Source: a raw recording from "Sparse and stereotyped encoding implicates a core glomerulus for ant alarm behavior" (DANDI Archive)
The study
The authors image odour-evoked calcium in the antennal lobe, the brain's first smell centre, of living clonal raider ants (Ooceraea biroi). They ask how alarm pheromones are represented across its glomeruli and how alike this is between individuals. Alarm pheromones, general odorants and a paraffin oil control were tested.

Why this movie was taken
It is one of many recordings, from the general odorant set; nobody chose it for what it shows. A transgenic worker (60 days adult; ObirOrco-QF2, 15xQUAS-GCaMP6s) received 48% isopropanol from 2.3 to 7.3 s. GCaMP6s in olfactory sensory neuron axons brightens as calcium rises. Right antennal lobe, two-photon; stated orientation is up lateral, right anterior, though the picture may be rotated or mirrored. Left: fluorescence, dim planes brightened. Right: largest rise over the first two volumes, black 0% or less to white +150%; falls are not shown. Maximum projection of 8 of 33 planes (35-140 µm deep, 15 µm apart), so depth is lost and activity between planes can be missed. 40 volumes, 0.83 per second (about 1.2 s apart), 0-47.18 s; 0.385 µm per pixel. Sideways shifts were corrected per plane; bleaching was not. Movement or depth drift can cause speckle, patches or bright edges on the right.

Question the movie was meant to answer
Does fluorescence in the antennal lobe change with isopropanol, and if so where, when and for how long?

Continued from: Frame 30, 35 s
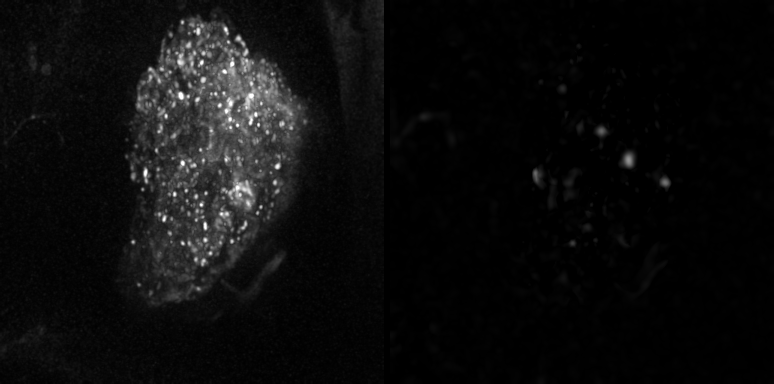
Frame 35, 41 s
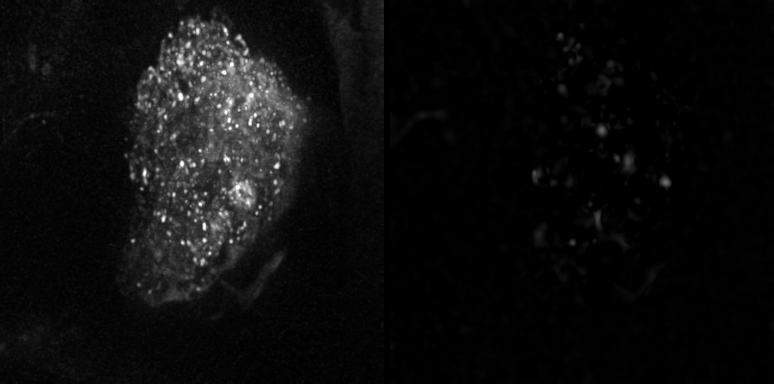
The ant's antennal lobe stays nearly still about 29-34 s after isopropanol ended, while the outside process keeps shifting and one of the steady sites begins to fade. The process's rise peaks as a doubled outline at 36 s, nearly vanishes by 39, returns faintly at 40 and fades again. The surviving paired spot broadens at 36 and 40 s, shrinks at 39 and is weak and diffuse by 41, about half its strength at 35 s. That unsteady decline weakens the case for steady firing there, which I had kept open at 35 s. Falling activity in its Orco axons or a punctum slipping out of its plane would both fit.

The spot near the facing margin and the one toward the narrow end barely change, while the opposite-margin crescent loses about 40%. New sites also emerge: small specks and a patch at the narrow end from about 38 s, and a streak in the lobe's interior from 39. Raw fluorescence at the streak rises by roughly 20%, so weak spontaneous firing is possible, but a small local displacement would do the same. The rounded glomerulus stays crisp and unfilled, with no sign of a delayed odour response.

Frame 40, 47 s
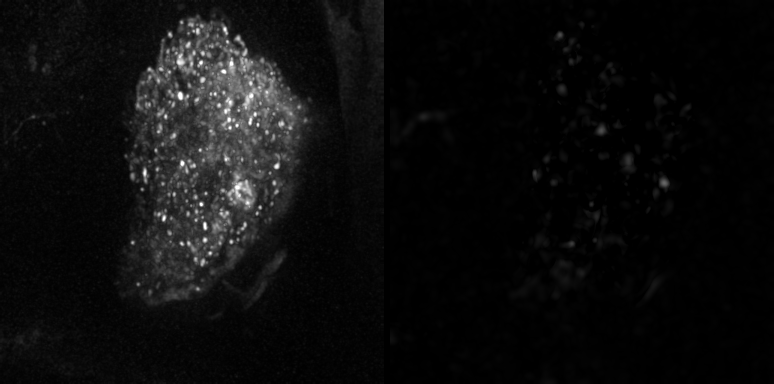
The ant's antennal lobe is close to its resting position when the recording ends, almost 40 s after isopropanol stopped, and no glomerulus has shown a response clearly tied to the odour. Only the outside process and the nearby end of the lobe still shift. The process's rise returns in its bent form at 42 and 44 s, collapses at 45 and is faint by 47, while a diffuse rise spreads through the nearby end of the lobe at 46 s. The interior streak strengthens at 44, shrinks at 45, lengthens at 46 and fades at 47. These reversals are small and could come from local displacement or weak firing, but they have no relation to the odour.

The spot near the facing margin stays almost constant, so steady firing or a locally displaced punctum both remain possible there. The rounded glomerulus keeps its outline without filling. A brief, weak response in a few Orco neuron types during isopropanol cannot be excluded, because movement overlapped the odour, the baseline was two volumes and tissue between planes was unsampled.

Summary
In the ant's antenna, Orco receptor neurons turn odour binding into spikes, and their axons carry these to glomeruli in the antennal lobe. GCaMP6s reports calcium entering those axon terminals. The axons were at rest at 0 s, and isopropanol arrived from 2.3 to 7.3 s. Small patches of apparent rise emerged at 5–6 s and spread abruptly at 7–8 s, as the lobe and the unlabelled process outside it were displaced. About 30% of the jump reversed by 10 s, and the rest lasted until a sudden collapse at 17 s, when the axons returned closer to their resting arrangement. The lobe was displaced again at 21 s and partly at 22–25 s, then stayed near its resting position from 28 s, while the process alone kept shifting. The opposite-margin patches collapsed at 17 s. The rounded glomerulus repeatedly regained its outline without filling with signal. A few compact sites later became brighter in raw fluorescence too, but none followed the odour. By 47 s most apparent rises had faded.

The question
The movie answers this only partly. Fluorescence changes in the antennal lobe during and after isopropanol, but I cannot assign a reliable response to any glomerulus. The early patches at 5–6 s have suitable timing, yet they are weak and overlap with movement. At 7–16 s, local losses of raw fluorescence are nearly as large as the gains and the lobe's average falls slightly, as expected if axons moved between planes. One interior spot jumped at 7 s, but it rose and fell with the displacement until it vanished at 28 s. A strong, lasting, lobe-wide response is therefore unlikely. Two other recordings support this reading. In the same ant, ethylpyrazine more than doubled the raw fluorescence of a horseshoe-shaped glomerulus, and another isopropanol trial produced much larger local gains than losses, though with movement. In earlier work, 48% isopropanol often activated the lobe broadly in 2-week-old workers but much more weakly in 2-month-old ones [PMC11265976], the age of this ant. A brief or weak response in a few glomeruli remains possible, because falls are hidden, the baseline is short and tissue between planes is unsampled.

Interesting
1. The lobe moved most from 7 to 27 s, whereas the outside process moved throughout. The process could be a trachea or nerve branch pulled by muscle, gut or haemolymph pumping. The lobe's first jump came late in the odour, and this ant's other isopropanol trial also shows an abrupt displacement during the odour, at about 5–6 s. Isopropanol or the airflow may therefore provoke a body movement. I am confident of movement but not of its cause. Faster imaging with a calcium-insensitive reference label and video of the mouthparts and abdomen would test this, with paraffin oil trials showing whether odour changes it.

2. The rounded glomerulus stands out at rest and looks granular when crisp (0 and 47 s). Its axons may be unusually dense, express more sensor or have higher resting calcium. Its distinctness is clear, but its identity and cause are guesses. A membrane reporter, synaptic staining and comparison across ants would help.

3. Dense bright puncta fill the lobe throughout, and three compact sites stood 60–90% above rest in raw fluorescence at 28–29 s, when the lobe was almost back in place. The puncta could be axonal swellings or sensor aggregates, and the brightened sites could be spontaneous firing or puncta displaced locally. I am sure they are present but unsure what they are. Finer depth sampling would separate firing from displacement, and antibody staining for GCaMP with synaptic and lysosomal markers, in young and old workers, would identify the puncta.

